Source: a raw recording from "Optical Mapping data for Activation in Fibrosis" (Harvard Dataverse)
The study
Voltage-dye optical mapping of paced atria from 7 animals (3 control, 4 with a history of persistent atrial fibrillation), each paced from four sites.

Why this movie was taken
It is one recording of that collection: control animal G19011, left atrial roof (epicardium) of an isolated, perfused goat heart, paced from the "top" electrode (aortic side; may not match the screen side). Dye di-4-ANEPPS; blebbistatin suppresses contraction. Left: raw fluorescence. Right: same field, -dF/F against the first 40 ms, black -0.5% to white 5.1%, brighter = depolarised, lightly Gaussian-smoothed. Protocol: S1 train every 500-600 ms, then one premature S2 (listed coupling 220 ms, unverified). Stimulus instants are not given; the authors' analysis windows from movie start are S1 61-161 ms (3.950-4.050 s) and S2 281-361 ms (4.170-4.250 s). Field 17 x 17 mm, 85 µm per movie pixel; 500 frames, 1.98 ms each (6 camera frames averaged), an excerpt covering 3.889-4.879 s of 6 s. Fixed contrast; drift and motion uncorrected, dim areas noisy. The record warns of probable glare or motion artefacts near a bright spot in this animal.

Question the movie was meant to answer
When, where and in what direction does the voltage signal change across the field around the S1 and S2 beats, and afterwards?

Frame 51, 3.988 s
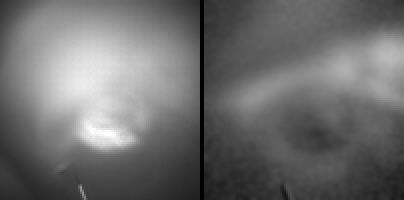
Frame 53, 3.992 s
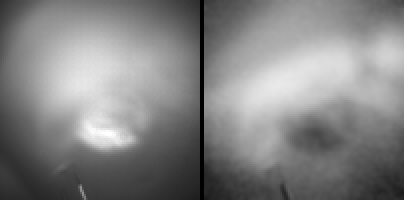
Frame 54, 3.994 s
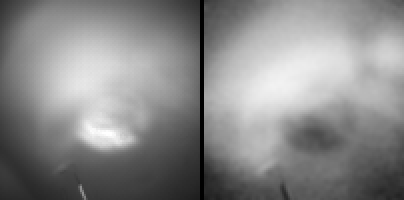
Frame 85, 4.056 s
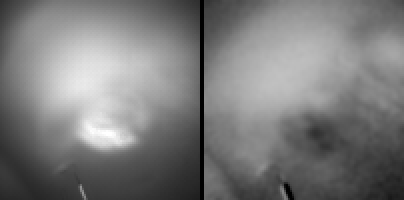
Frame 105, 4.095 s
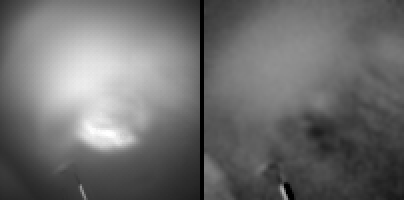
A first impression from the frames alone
About 15 mm of muscle fires almost at once as a curved line, then excitation widens to both sides, in S1 and again in S2. Seen: within about 2-4 ms the band rises along nearly its whole length (3.984-3.988 s and 4.197-4.200 s). Both flanks then brighten, and the curve has the same shape in both beats. Known: surface conduction near 1 m/s cannot cover this length in that time. A collision line would be the last muscle to fire, with fronts converging on it, but here the band completes first and grows outward. Inference: the band may be a line of epicardial breakthrough over a deeper fast bundle, or the place where an intramural front meets the surface. The curve would then trace fibre architecture beneath the epicardium. The identical shape at 212 ms coupling favours fixed structure over a rate-dependent path. A broad front arriving nearly parallel to the band remains possible.

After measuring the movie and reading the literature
Atrial muscle lights up along a curved line
In both recorded beats of one paced goat heart, about 14 mm of the left atrial surface fires within roughly 3 ms along a curved strip before the muscle beside it, possibly because the wave came up from below, which was not tested.

No test available here can show where the wave was before it reached the surface: there is no endocardial map, histology, second pacing site or full-rate recording. What follows is one heart, one pacing site, two beats.

In both beats, muscle along a curved strip of the left atrial roof fires first and both sides follow. Fourteen points over 13.7 mm cross half-upstroke within 3.3 ms in S1 and 2.6 ms in S2. The strip precedes its flanks in 13 of 13 columns on each side, in both beats, with two estimators. The two maps agree, r=0.91. The observation stands.

The strip is not uniform. The right end, at the field edge, leads, and times run leftward at an apparent 2.3-3.1 m/s. The left end is a second early site, ahead of the middle by 0.44 and 0.63 ms. That is less than one frame, but it exceeds noise and repeats. Modelled surface waves at 0.9 m/s, averaged over six frames and blurred as here, put the left end later instead. Averaging and blur therefore do not readily produce the pattern, and glare subtraction, motion and saturation checks do not explain it. The excerpt holds only these two beats.

Several results weaken the case. Spread outward looks ordinary by steepest slope, 0.5-1.1 m/s, but by half-upstroke it is 1.1-2.1 m/s. Much of this heart's field is fast. A plain wave from top centre would cross the strip in 4.5-4.8 ms, so the short span alone proves little. Other hearts have shorter two-sided early strips, up to 10.2 mm, though none of 10 beats in five hearts reaches the length here. Upstroke shape is inconclusive, and the early signal at top and low centre may be scatter.

Outward spread is slower in S2 in most columns with both estimators, while strip timing does not lengthen. That suits a wave arriving at the strip from elsewhere. Excitation surfacing from depth, or obliquely, with at least two early sites is my preferred account, about 60%. A broad front running beneath the surface from the top or right edge is close to it. A beat not started at the named electrode stays open: 212 ms measured, 220 listed. Fibre architecture is untested.

The source paper counts slow-conduction areas and does not discuss this. The nearest paper opened shows near-simultaneous optical activation in rabbit ventricle from a front arriving from depth. Only the paced curved strip in a control atrium is new.

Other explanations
Broad front from outside the field, nearly parallel to the band, about 25%. For: right edge leads; the foot appears early at top centre; a top-centre wave would cross the band in about 4.5-4.8 ms. Against: the surface between the top edge and the band has its steepest rise later than the band (about 103 against 100.5 ms), and the modelled wave puts the left end 1.8 ms late where it is early. It survives if the front runs beneath the surface, which merges with the preferred account.

One fast superficial bundle, right to left, about 10%. For: smooth gradient over the right ~8 mm. Against: order reverses on the left in both beats; 2.3-3.1 m/s is too fast for working atrial muscle (established knowledge).

Optical or processing artefact for the band itself, about 5%. Against: checks, and the averaging/blur model. Scatter and glare probably do distort timing in the bright patch, the dim lower right and part of the lower flank, and may make 50% speeds too high.

Collision line. Rejected: it would fire last; the band fires before both flanks.

Beat not driven by the named electrode. Open. Measured interval 212 ms; the table lists 220 ms for Control 3, top (pairing with this animal inferred).

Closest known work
PMC4400155, opened, nearest. Rabbit left ventricle: with atrial pacing the optical map shows near-simultaneous surface activation (about 2 ms) because the wave travels from endocardium to epicardium. Same: near-simultaneous optical activation from a front arriving from depth. Differs: ventricle with Purkinje supply, a whole area, and depth measured by microelectrode.

PMC7047215, passages opened. Model and human right atrial maps in AF: an epicardial breakthrough appears, then spreads on both sides; cites goat endo-epicardial dissociation (Eckstein 2011, not opened). Differs: AF, focal, not a paced strip.

PMC13098657, passages opened. Human left atrial posterior wall, asynchronous endo-epicardial activation in AF. Differs: electrodes, AF, no strip.

PMC12328907 and PMC11225292, search openings only. Septopulmonary bundle conduction at the roof in flutter.

Left as new: only a paced, curved, two-site early strip of about 14 mm in one control left atrial roof.

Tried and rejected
- Single sweep along the band: rejected by reversed order on the left.
- Span alone as proof of breakthrough: rejected; a top-centre wave at 0.9 m/s gives 4.5-4.8 ms.
- 'Ordinary' outward speed as a firm contrast: weakened; estimator-dependent, 0.5-1.1 against 1.1-2.1 m/s.
- 'No such strip elsewhere': narrowed; shorter strips up to 10.2 mm occur.
- Common-mode glare compressing times: span changed by 0.4 ms or less.
- Motion or duplicated frames: not found.
- Upstroke shape as depth test: inconclusive.
- 10% and 20% threshold maps: dominated by the foot in dim regions.

